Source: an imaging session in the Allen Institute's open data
# After the grating ends: a pause, a rebound and a slow climb in mouse visual cortex

In this mouse, some of the largest events in visual cortex happened while the screen was blank. When a grating ended, especially a rare one, neurons across two visual areas fell quiet together. They reached a trough 0.2 s later and rebounded a tenth of a second after that. If the screen then stayed gray, about a third of the neurons climbed in activity until the next grating cut them off. Averaged over all cells, a missing grating produced as much activity as any of the rare gratings meant to surprise the animal.

Such activity is often read as a prediction error, a signal that the world has departed from expectation. Most of it here fits a simpler account, in which each grating suppresses much of the circuit and the circuit recovers at a pace set by the preceding minutes.

## The circuit and the experiment

Primary visual cortex (V1) receives the retina's signals through the thalamus, mainly in its middle layers. It exchanges dense connections with its neighbor, the lateromedial area (LM). In both areas, excitatory cells tuned to particular edges and motions are held in check by local inhibitory cells.

This Allen Institute OpenScope session followed 2,166 neurons for 73 minutes in one 15-week-old male mouse, 1,199 in V1 and 967 in LM. Each area was imaged 9.5 times a second at four depths, near 60, 195, 320 and 405 µm. These probably span layers 2 to 5, and the true depths may be greater. The two patches viewed overlapping parts of the screen. A fast calcium indicator, jGCaMP8s, was concentrated in the cell bodies of excitatory and inhibitory neurons alike. Activity is given as ΔF/F, the percentage change in a cell's fluorescence. Tuned responses began 50–75 ms after a grating appeared.

The mouse had no task and mostly sat still, moving its wheel 11% of the time. Gratings lasted 0.37 s and were separated by 0.33 s of gray. In the 27-minute **oddball block**, one drifting grating, the standard, appeared 2,134 times. Four rare events replaced it 35 times each: a grating turned by 45°, one turned by 90°, a frozen grating, and an omission. The three rare gratings are called deviants.

Six-minute **mixed blocks** came before and after. They kept the same beat but shuffled 14 directions, frozen gratings and blanks, so no particular image could be expected. After five further minutes of gapless gratings, an **irregular block** showed the standard after unpredictable gaps, mostly 0.13–1.5 s long.

## 1. About a third of neurons climb when a grating is omitted

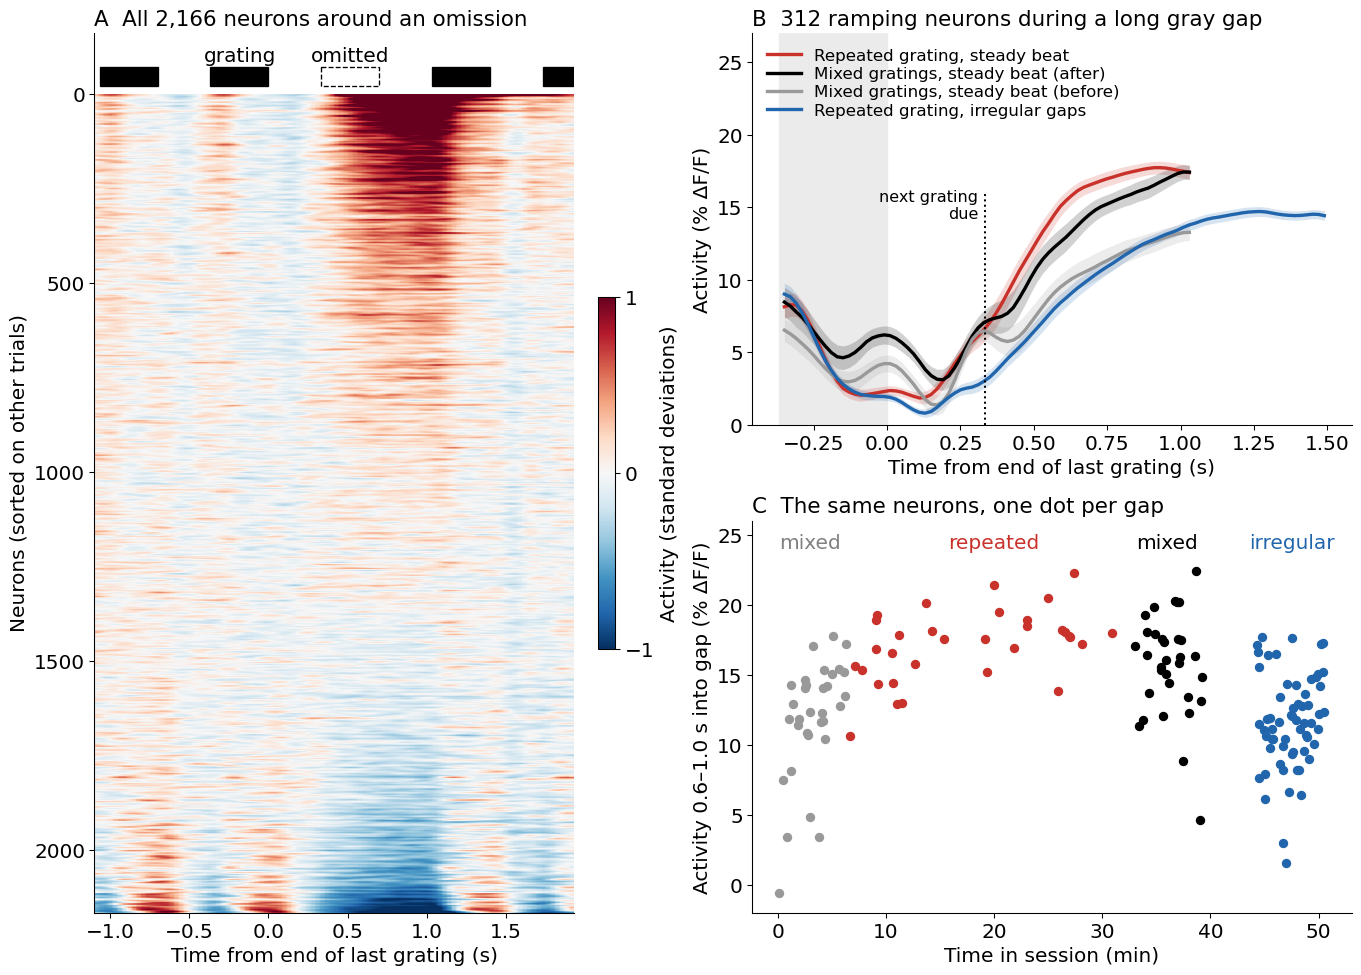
During an omission, 814 neurons (38%) were more active than at the same point of an ordinary cycle, and 22% were less active (panel A). The same cells responded on separate halves of the trials (correlation 0.93). The more active group, the omission cells, occurred at every depth and made up 43% of V1 and 31% of LM. Their median increase was 7% ΔF/F, and about 130 strong cells supplied half of the total. Three-quarters of omission cells, 28% of all neurons, clearly rose above their own level early in the gap.

The mean of the whole population peaked at 6.5% ΔF/F during omissions, against 4.5% for the standard and 5.3–6.4% for the deviants. Omissions did not measurably change the pupil, gaze or wheel. Even with all the glow from surrounding tissue subtracted, 30% of neurons still counted as omission cells.

The climb did not wait for the missing grating. It began about 0.2 s after an ordinary standard ended, before the next was due. Normally the next grating interrupted it. During an omission it continued for most of a second, and the returning grating halved it within 0.3 s. Of the omission cells, 70% also climbed during long gaps in the irregular block, where there was no beat to violate. Only 13% of other cells did. Nor were they dedicated detectors of absence, since 81% were tuned to grating direction.

The likely mechanism is release from suppression. A full-screen grating drives a minority of cells and, through inhibition, holds down many others, which recover once it is gone. Earlier work found omission ramps prominent in VIP cells, a small class of inhibitory neurons, and rare in excitatory cells (Garrett and colleagues, eLife, 2020). The ramping cells here are far too numerous to be mainly VIP cells, so many are probably excitatory. That study used natural images and trained mice, which may explain the difference.

## 2. The climb depends on recent history more than on which image was expected

Panels B and C follow 312 ramping cells, identified from separate gaps in the irregular block so that the choice does not favor omissions. Between 0.6 and 1.0 s into the gray, they reached 17.2% ΔF/F during omissions. They reached nearly as much, 15.8%, during blanks in the following mixed block, where no particular grating was expected. The whole population was also similar, at 5.9% and 5.6%.

Omissions nevertheless kept an edge. With the mouse still, they drove the ramping cells 18% more than blanks did (95% interval 6–33%). Omission cells favored them by 31%, even on trials not used to pick the cells. Expectation could explain this, but so could the different gratings that preceded the gaps.

Two other things mattered more. First, the climb developed with exposure. It doubled within the opening mixed block, from 7.4% for the first five blanks to 14.9% for the last five, before any grating had become the standard. Most of that change came in the first minute, when the mouse may still have been settling.

Second, it was slower and smaller in the irregular block, reaching only 11.8% at the same delay after the same grating. The difference survived matching for pupil size. It was already present just before the next grating would have been due, at 5.7% against 2.6%. These cells were therefore rising faster under the steady beat before anything had gone missing.

This could reflect a learned expectation of timing. However, the irregular block came later and was also sparser, with gratings on screen 31% of the time instead of 52%. The standard was more potent there, driving its tuned cells to 15% ΔF/F rather than 9%. A study that matched the average gap found no difference between steady and irregular timing in other visual and parietal areas (Science Advances, 2026; PMC13496207). My guess is that minutes of dense stimulation weaken the suppression that each grating leaves behind. Any such adjustment is probably slow, because the number of gratings in the preceding 3–15 s did not predict the climb.

## 3. The end of a grating briefly quiets both areas

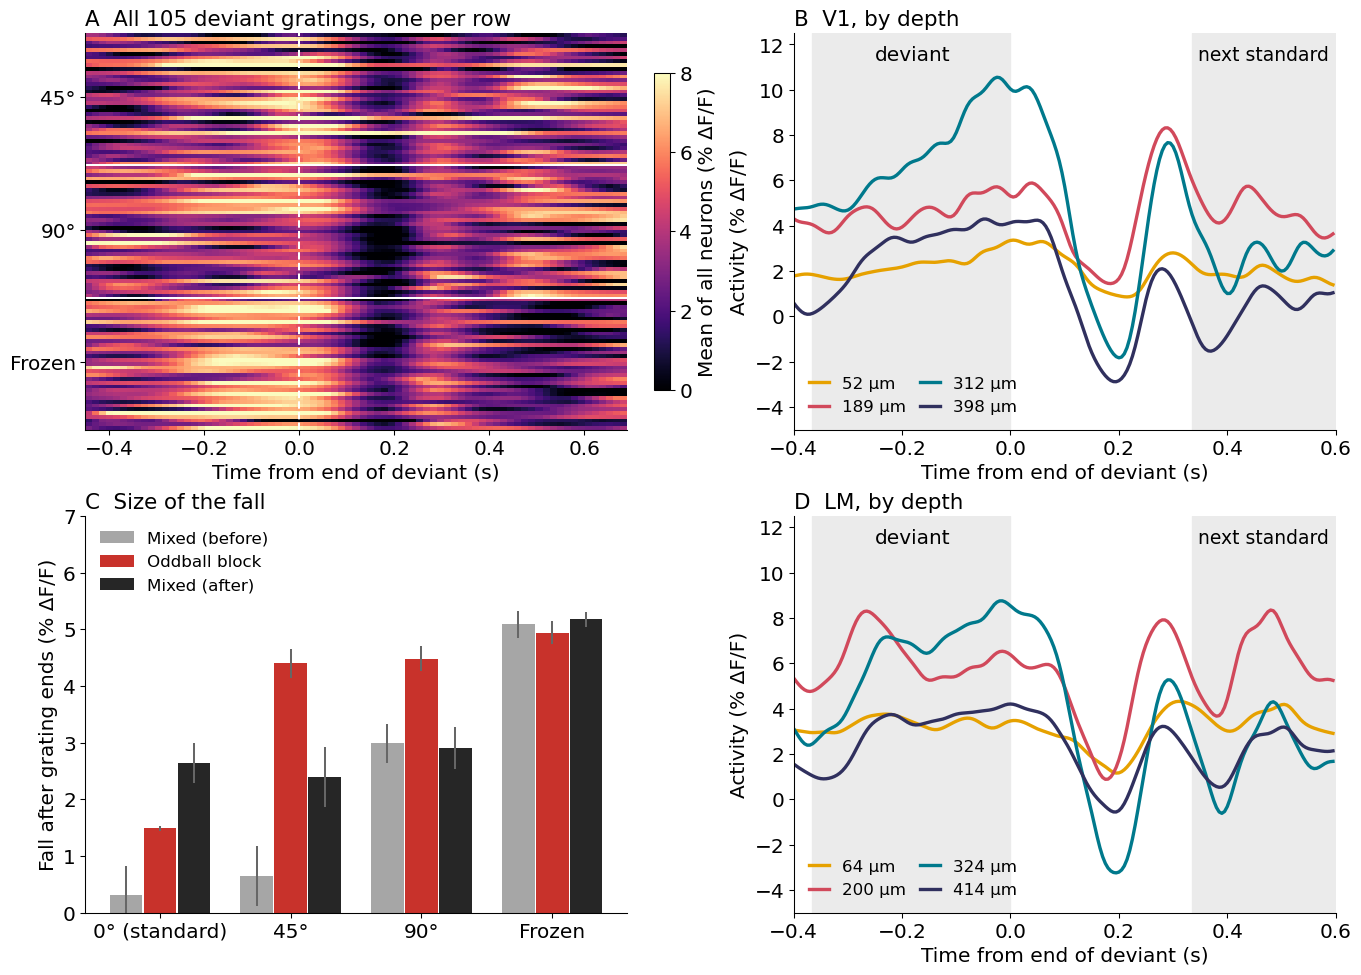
After a deviant disappeared, population activity dropped by 4.6% ΔF/F, three times the 1.5% drop after a standard. The fall exceeded 2% on 100 of the 105 deviant trials (panel A). All eight sites reached a trough 175–215 ms after the grating ended and rebounded at 280–310 ms, before the next grating appeared (panels B and D). Estimated firing in the trough was about a third of its usual level.

Overall, 65% of neurons fell and 1% rose. The pause was most widespread in the deeper tissue, taking in 94% of cells near 320 µm and 86% near 405 µm, against about 40% above. The rebound was relatively strongest near 195 µm, where in V1 it overshot the response to the deviant itself. It was small after standards and almost absent in the irregular block.

Driven cells switching off is probably not the whole explanation, because cells that the deviant had not excited also dropped, by 2–3% ΔF/F. No eye or wheel movement accompanied the pause, and its size after deviants was unrelated to pupil size. Subtracting all the surrounding glow roughly halved the drop in unexcited cells and lowered the falling fraction to 37%, against 2% rising.

A second, shallower trough followed about 0.2 s after the first, as it did in the mixed blocks when no further grating arrived. This spacing suggests a quickly damped rhythm near 5 Hz. Visual stimuli are known to trigger 3–5 Hz voltage oscillations that make mouse V1 less responsive (Einstein and colleagues, Journal of Neuroscience, 2017). Such rhythms have been tied to the loop between thalamus and cortex (Nestvogel and McCormick, Neuron, 2022). A brief loss of thalamic drive would explain why both areas pause together. This is an inference, since neither voltage nor the thalamus was recorded.

The pause is not specific to surprise, since it also followed gratings in the mixed blocks (panel C). Turned gratings did produce a larger fall as deviants: 4.4% against 1.5% for 45°, and 4.5% against 2.9% for 90°. The frozen grating, a rare still image among moving ones, produced a fall of about 5% in every context.

## 4. Repetition halves the response, while rarity adds less

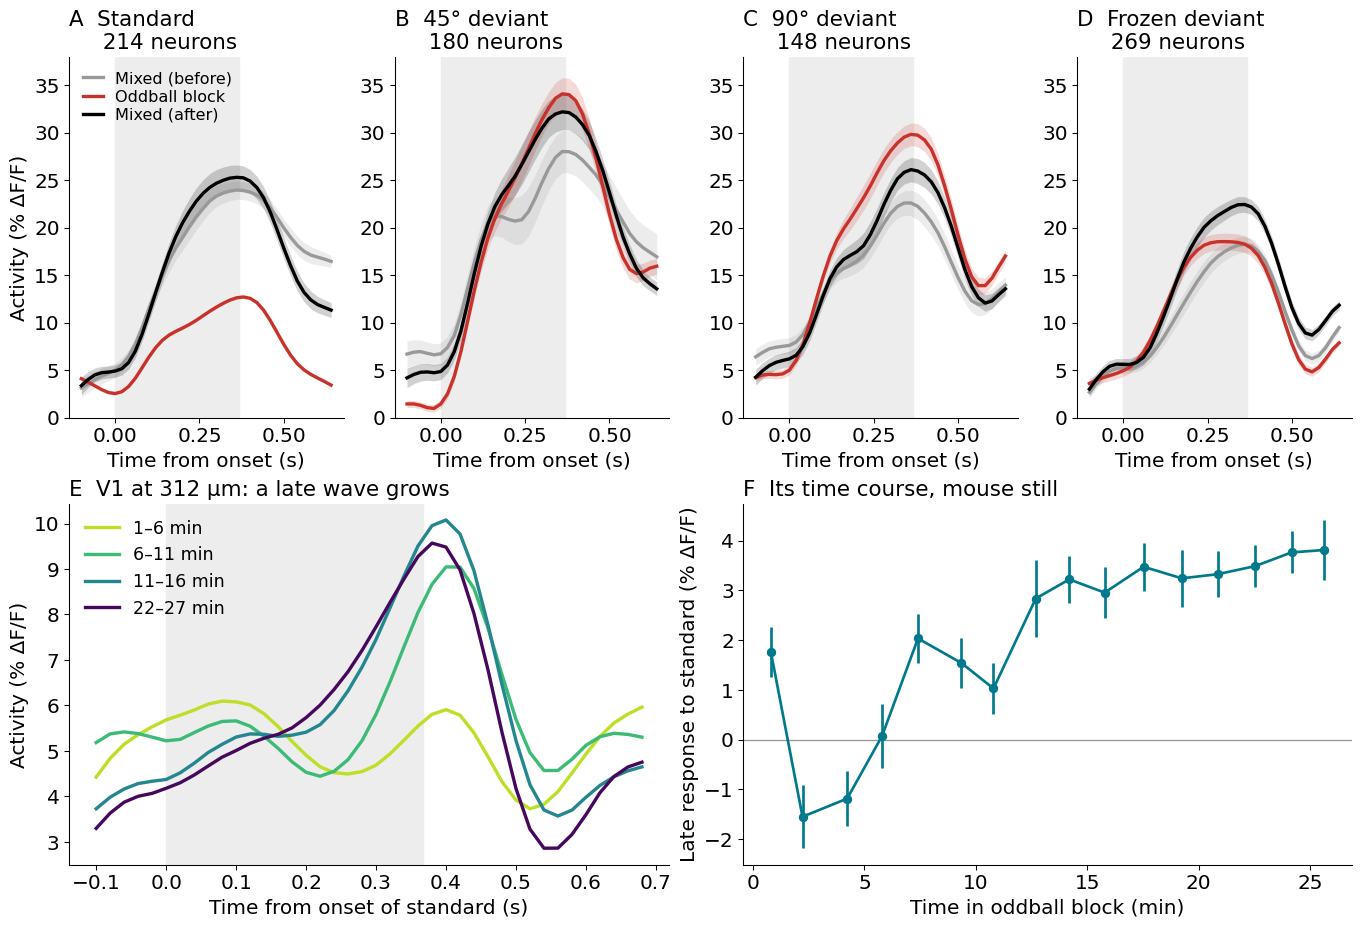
The 214 cells tuned to the standard were half as active when it repeated as when it appeared among other gratings (panel A). With the mouse still, their activity fell from 19% ΔF/F in the first 15 s to 12% over the rest of the first minute. It reached a low of 7% between two and five minutes. Judging from the few presentations available, it recovered about half a minute after repetition stopped. Such stimulus-specific adaptation is well known and is usually attributed to weakened synapses and local inhibition.

A single interruption could partly refresh these cells. After an omission or a 90° deviant, their estimated firing to the next standard was about 40% higher than to the previous one. It was unchanged after a 45° deviant and about 30% lower after the frozen grating, which shares the standard's orientation and drove the same cells.

Enhancement of the deviants was modest (panels B–D). Cells tuned to 90° were 24% more active when it was a deviant than in the mixed blocks (95% interval 10–40%). The figure was 7% for 45° and −3% for the frozen grating, neither distinguishable from zero. Measured from the level just before the grating, which was lower among the standards, the 90° response gained 46% and the 45° response 31%.

Other work places deviance detection first in the upper layers. Here the 90° enhancement was 38% below 300 µm and only 9% above, although the gap narrowed when measured from the preceding level, and very few of the topmost cells contributed. One possible explanation of the enhancement needs no prediction. Adapting the cells that prefer the standard would relieve the inhibition they impose on cells that prefer the perpendicular grating. The 45° and frozen gratings share more of their input with the standard and would gain less.

## 5. A late response fades, then regrows over tens of minutes

Adaptation did not simply deepen with time. A wave of activity came late in the standard, peaking about 0.4 s after onset, most clearly in V1 at 312 µm (panels E and F). There it measured 2–3% ΔF/F in the first minute and then vanished. At matched pupil size, it regrew from −0.5% in minutes 1–6 to +3.5% in the last five minutes. The pause after each standard grew with it, from 0.3% to about 2%.

After allowing for pupil size and gaze, the late response grew in 33% of all neurons and shrank in 2%. At that V1 depth it grew in half of the cells. Drift of the microscope is an unlikely cause. The focus moved only 2–7 µm over the session, and the resting brightness of these cells changed by less than 1% across the block.

For the standard this was a recovery, because the same grating had already evoked a late wave of about 5% in the opening mixed block. Other directions made a real gain, from 0.6% before the oddball block to 3.3% after it in the still mouse. Within both mixed blocks, too, the wave faded after the first two minutes.

Prolonged rhythmic stimulation may make the circuit swing more widely with each beat. A slow change of brain state that the pupil does not reveal could do the same.

## 6. Arousal pushes shallow and deep neurons in opposite directions

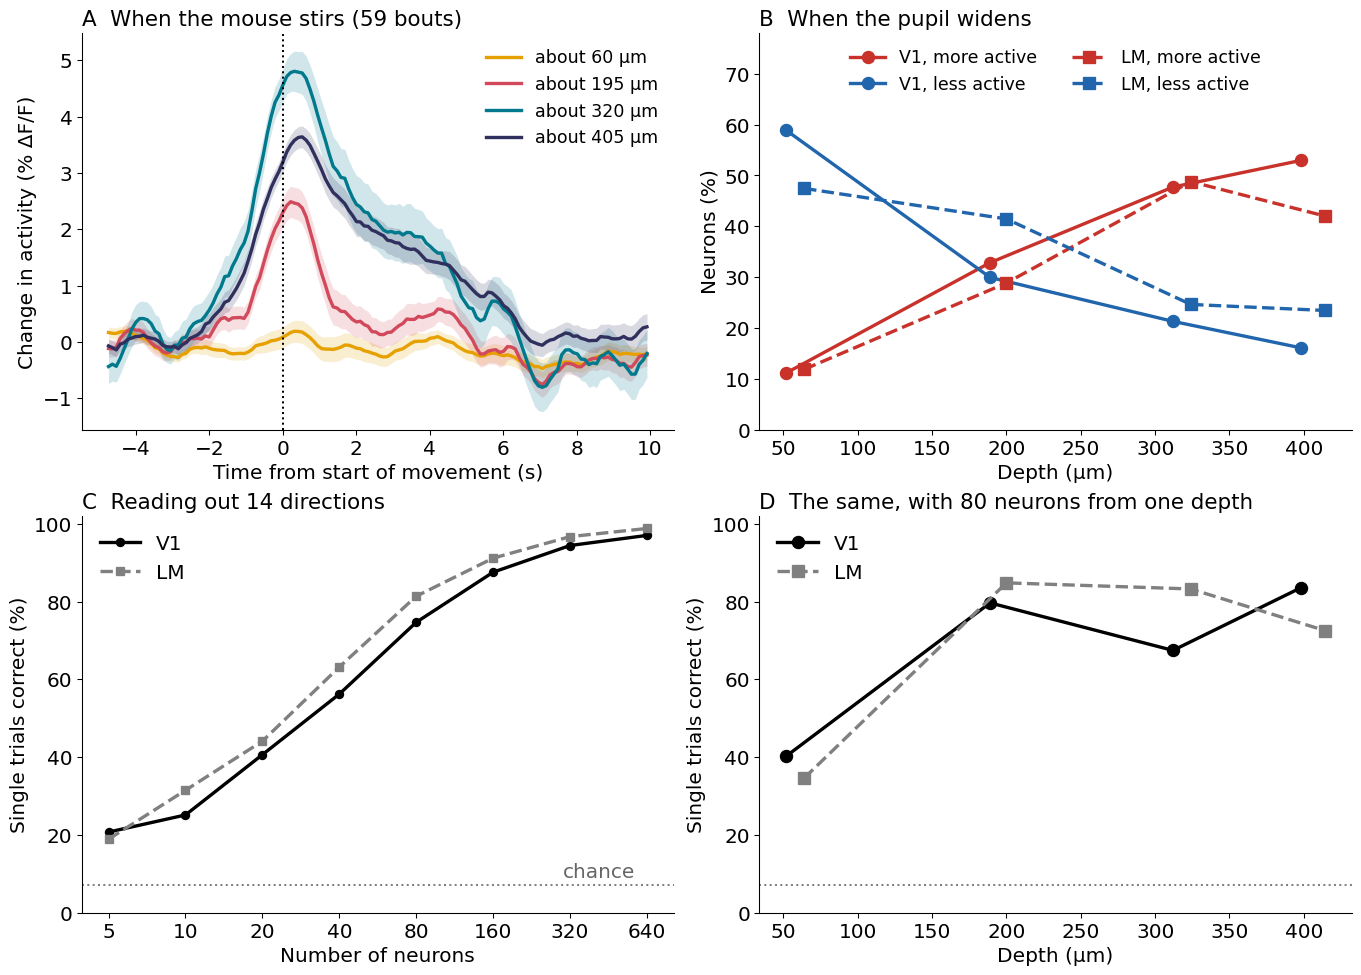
The mouse stirred in short bouts, and its pupil widened with them. Deep neurons began to rise about a second before a bout got under way, or half a second before the wheel's first twitch. The mean of the shallowest cells stayed nearly flat (panel A).

Single cells showed a reversal with depth in both areas (panel B). Near 60 µm, 53% of neurons became less active as the pupil widened and only 11% became more active. Near 195 µm the two groups were about equal. At both deeper levels, 48% became more active and 20–23% less active.

Each cell largely kept its relation to the pupil in later blocks (correlation 0.83). The pattern also held while the wheel was still (0.70), which argues against brain movement as its source. Subtracting all the surrounding glow preserved the reversal between 60 and 320 µm, but left the two groups equal at 405 µm.

Arousal could matter as much as stimulus history. Movement doubled the activity of the adapted standard cells, from 9% to 19% ΔF/F, close to their average in the mixed blocks. Acetylcholine, noradrenaline and thalamic drive are all known to increase with arousal. Stronger thalamic input to the deeper cells, together with more inhibition near the surface, would produce this gradient. The session cannot test that guess.

## 7. Eighty random cells carry most of the message

Responses depended on grating direction in 84% of neurons. On held-out single trials, 20 randomly chosen cells identified which of 14 directions had appeared 42% of the time, against 7% by chance. Eighty cells reached 80% and 320 cells reached 95%, with LM slightly ahead of V1 (panel C). The code was stable: a whole-population readout learned before the oddball block was 99% correct after it.

Other variables were also widely available. Twenty random cells told an omission from a standard with 91% accuracy, where chance is 50%. Eighty cells accounted for 68% of the variance in pupil size.

The shallowest cells again stood apart. Only 56% were tuned, against 82–94% deeper down. Eighty of them identified direction on 35–40% of trials, against 68–85% at the other depths (panel D). A similar rise in responsiveness with depth has been reported in anesthetized mice (eNeuro, 2020; PMC7092962). The shallowest cells may prefer stimuli other than full-screen gratings, although weaker optical signals could contribute.

## 8. Cells fluctuate together according to how arousal affects them

Across repeats of the standard in the still mouse, the average pair of neurons was only weakly correlated, at 0.03. The strongest shared fluctuation accounted for 5% of the variance, about twelve times the chance level. Removing shared variability improved the 80-cell readout of direction by at most four percentage points.

Pairs with one cell in V1 and one in LM, which cannot share stray light from neighboring tissue, reveal which cells act together. These pairs averaged 0.021. Similar direction tuning raised the correlation to 0.037. Two cells that were both excited by arousal in other blocks reached 0.069, while cells with opposite relations to arousal were uncorrelated. Subtracting all the surrounding glow cut the average to a third but kept this order.

During gratings, the clearest group spanning the two areas was thus the mostly deep, arousal-excited population. Arousal keeps fluctuating at rest, and pupil size accounted for a third of their correlation. Two omission cells reached only 0.028 during gratings. In long gray gaps, however, they were as correlated as the arousal-excited cells, at twice the average.

## What this session suggests

In this one mouse, the second after a grating had a reproducible structure: a shared pause, often a rebound, and a climb in a large, stable set of cells. Adaptation, arousal and minutes of exposure each changed responses about twofold, while rarity added at most about half to the responses of tuned cells. The best remaining candidates for true prediction are the edge of omissions over blanks and the faster climb under a steady beat. Alternating steady and irregular blocks with the same average gap would show whether these neurons learn when the next image is due or only adapt to how often images come.

